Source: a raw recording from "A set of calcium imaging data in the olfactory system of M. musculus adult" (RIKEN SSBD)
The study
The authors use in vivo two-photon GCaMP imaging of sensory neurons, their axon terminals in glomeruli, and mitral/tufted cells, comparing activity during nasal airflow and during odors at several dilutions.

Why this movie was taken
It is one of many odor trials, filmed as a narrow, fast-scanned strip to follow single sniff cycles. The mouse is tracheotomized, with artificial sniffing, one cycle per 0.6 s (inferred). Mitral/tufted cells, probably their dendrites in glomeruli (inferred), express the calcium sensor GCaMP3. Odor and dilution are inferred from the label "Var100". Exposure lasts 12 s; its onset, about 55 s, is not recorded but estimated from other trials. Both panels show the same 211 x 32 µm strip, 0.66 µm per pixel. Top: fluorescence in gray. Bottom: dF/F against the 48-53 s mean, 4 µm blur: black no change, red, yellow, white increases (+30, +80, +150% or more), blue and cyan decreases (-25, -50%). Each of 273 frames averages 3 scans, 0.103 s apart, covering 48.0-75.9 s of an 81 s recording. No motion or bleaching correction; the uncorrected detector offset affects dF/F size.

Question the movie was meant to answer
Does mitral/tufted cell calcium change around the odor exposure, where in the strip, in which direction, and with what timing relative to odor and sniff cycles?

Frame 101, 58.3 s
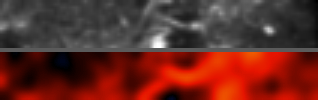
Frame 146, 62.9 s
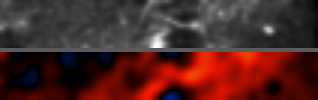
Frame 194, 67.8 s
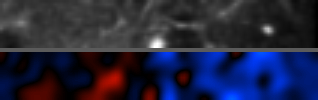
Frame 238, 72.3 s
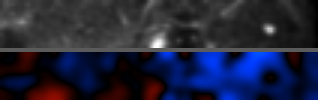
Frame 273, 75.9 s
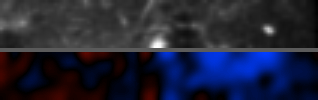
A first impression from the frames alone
After odor, the most excited dendrites lose both resting calcium and airflow rhythm while nearby strands keep their rhythm. Seen: this neuropil crosses its pre-odor mean by about 67.4 s, reaches about -15% by 67.8 s and is still low at 75.9 s. The notes measured its airflow swing near 72 s at about 1%, against 4-5% before odor, while the strands kept about two thirds of theirs. Known: sensory adaptation and glomerular inhibition can outlast an odor. Inference: the loss is confined to the odor-driven channel, so it could act as a local trace of recent odor that also silences airflow input. The low level alone could be partly optical; the selective rhythm loss is harder to explain that way.

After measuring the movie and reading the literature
After odor, odor-excited dendrites nearly lose airflow rhythm
In 4 of 4 odor trials of one field in one mouse, the tissue most excited by a 12-second odor then dropped below its earlier calcium level and almost stopped pulsing with each artificial sniff for several seconds, while fibers less than 50 micrometers away kept most of their pulse.

What was not tested comes first. The dataset offered no blank, weak-odor or sensory-terminal trials for this field, and no reference dye. Odor specificity, mechanism and any memory role are open. All counts concern four trials of one field in one mouse.

Before odor, calcium in dendrites on the right of the strip pulses with each 0.6 s artificial sniff. Odor raises it strongly. After odor, in 4 of 4 trials, this neuropil drops below its earlier level and nearly stops pulsing, while one neighboring strand keeps 59-66% of its pulse. In the main movie's dF/F panel the neuropil pulse goes from 4.8% to 0.7%, then 1.8%. No pre-odor window of equal length comes close (lowest 6.1% against 0.5-1.4% after odor, gray panel), and a phase-free measure agrees. The strand's steady phase in the main movie shows that airflow continued.

Common artefacts do not explain it. A bright spot nearby keeps its shape, and left-field and strand textures persist. Registration leaves the loss in place, and every trial starts from the same baseline. Frame averaging acts equally before and after odor. The movie ends before recovery is complete.

Several measurements narrow the first reader's account. The loss is not confined to the named neuropil: the node, a lower spot and far-right tissue lose most of their pulse and recover at different speeds. The strand loses about a third, and the left field most of its small pulse. Retention is lower where odor response is larger only when the strand area is included; inside the right side the relation vanishes (-0.05 to +0.20), and brightness matters instead. I therefore do not claim grading by odor strength. The contrast is between one strongly excited region and one weakly excited strand of unknown origin.

Low calcium and lost rhythm may be one effect, if 'resting' calcium includes a plateau kept up by airflow. Pooled cycles fit this (intercept 0.65-0.76, measured 0.66-0.75), but pre-odor cycles alone do not (0.90-0.94), and in the main movie rhythm begins to recover while the level does not. GCaMP3 nonlinearity could exaggerate the loss.

The best explanation is a transient loss of airflow-driven activity after strong odor drive, through adapted sensory input, local inhibition or both. The nearest paper opened, PMC4585128, shows that prolonged odor weakens later glomerular odor responses. What remains new is the near-loss of odor-free airflow rhythm within seconds, beside a strand that keeps it. The probable source paper and a 2013 afterimage paper could not be read, so novelty stays modest. Blank trials and sensory-terminal imaging are the next tests.

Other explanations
1. Focus or lateral shift. For: small drift, an oblique fiber appears after odor, neuropil texture changes. Against: spot, left and strand textures preserved, 4 of 4 trials, lost after registration. The fiber is probably unmasked by dimmer neuropil. About 4%.
2. Bleaching. Against: left field -4 to +2%, rhythm recovers, equal baselines. About 1%.
3. Indicator nonlinearity: weak sniff-locked spiking invisible at low calcium. For: known GCaMP3 property. Against: lower spot and far right fall equally low yet keep about 27-43% of their rhythm at 68-72 s. About 10% as the sole cause of rhythm loss.
4. Weaker airflow for the whole field. For: strand and left field also lose rhythm. Against: cannot explain 0.06-0.17 retention in neuropil beside 0.59-0.66 in strand. About 3%; may contribute.
5. Inhibition of mitral/tufted cells with normal sensory input. Not excluded.
6. The strand is another cell type or another glomerulus, weakly driven by odor (+6 to +19%), or partly a movement signal. Not excluded; with one strand the contrast may not be about odor drive at all.

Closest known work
Nearest opened: PMC4585128. 30 s of odor lowers mitral/tufted glomerular GCaMP2 responses to later odors to about 70% at 1 min, recovering by 6 min; its title attributes this to reduced peripheral input. Same: after-effect in odor-activated glomeruli. Left as new: loss of odor-free airflow rhythm within 1-2 s of offset, seconds-scale recovery, beside a strand that keeps it.
PMC8474650 (opened): output adapts more than input; 2/500 output measurements show off-activity then suppression. No airflow rhythm in passages read.
PMC8059884 (opened): suppressive mitral/tufted responses nearly always accompany lower glutamate input. Supports reduced drive; scoring window ends 0.5 s after odor.
PMC13116878 (opened): basal glomerular activity depends partly on airflow. No post-odor loss in passages read.
PMC7378796 (opened): sniff-locking in sensory and projection neurons; no post-odor loss in passages read.
PMC6397952 (opened): spike responses to concentration decrements over sniffs.
PMC3761593 (Patterson 2013, 'odor afterimage'; reference list in a check, not open): possibly nearer; not read.

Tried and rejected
My earlier statement that the loss is graded with odor response is withdrawn. Over all blocks Spearman was -0.32 to -0.51, but without the strand area (x>=195, 44-45 overlapping blocks) it was -0.05 to +0.20, and for x205-265 -0.03 to +0.29. The overall correlation is a contrast between strand area and right side. Inside the right side retention instead falls with brightness (-0.41 to -0.80), so indicator level, out-of-focus light or different tissue may shape the map.
The drop map barely matches the odor map over the strip (magnitude at most 0.19; within the right neuropil -0.11 to -0.42); it follows the pre-odor rhythm map better (-0.44 to -0.50), partly through shared brightness.
Pre-odor-only fit did not predict the floor.
Focus, motion, bleaching, clipping, phase jitter and stopped airflow rejected as main causes.
Averaging: each frame averages 3 scans, which attenuates a 0.6 s rhythm equally before and after odor. The excerpt (48-75.9 s) truncates recovery. The first view used a blurred dF/F map; the loss is also in the gray panel.

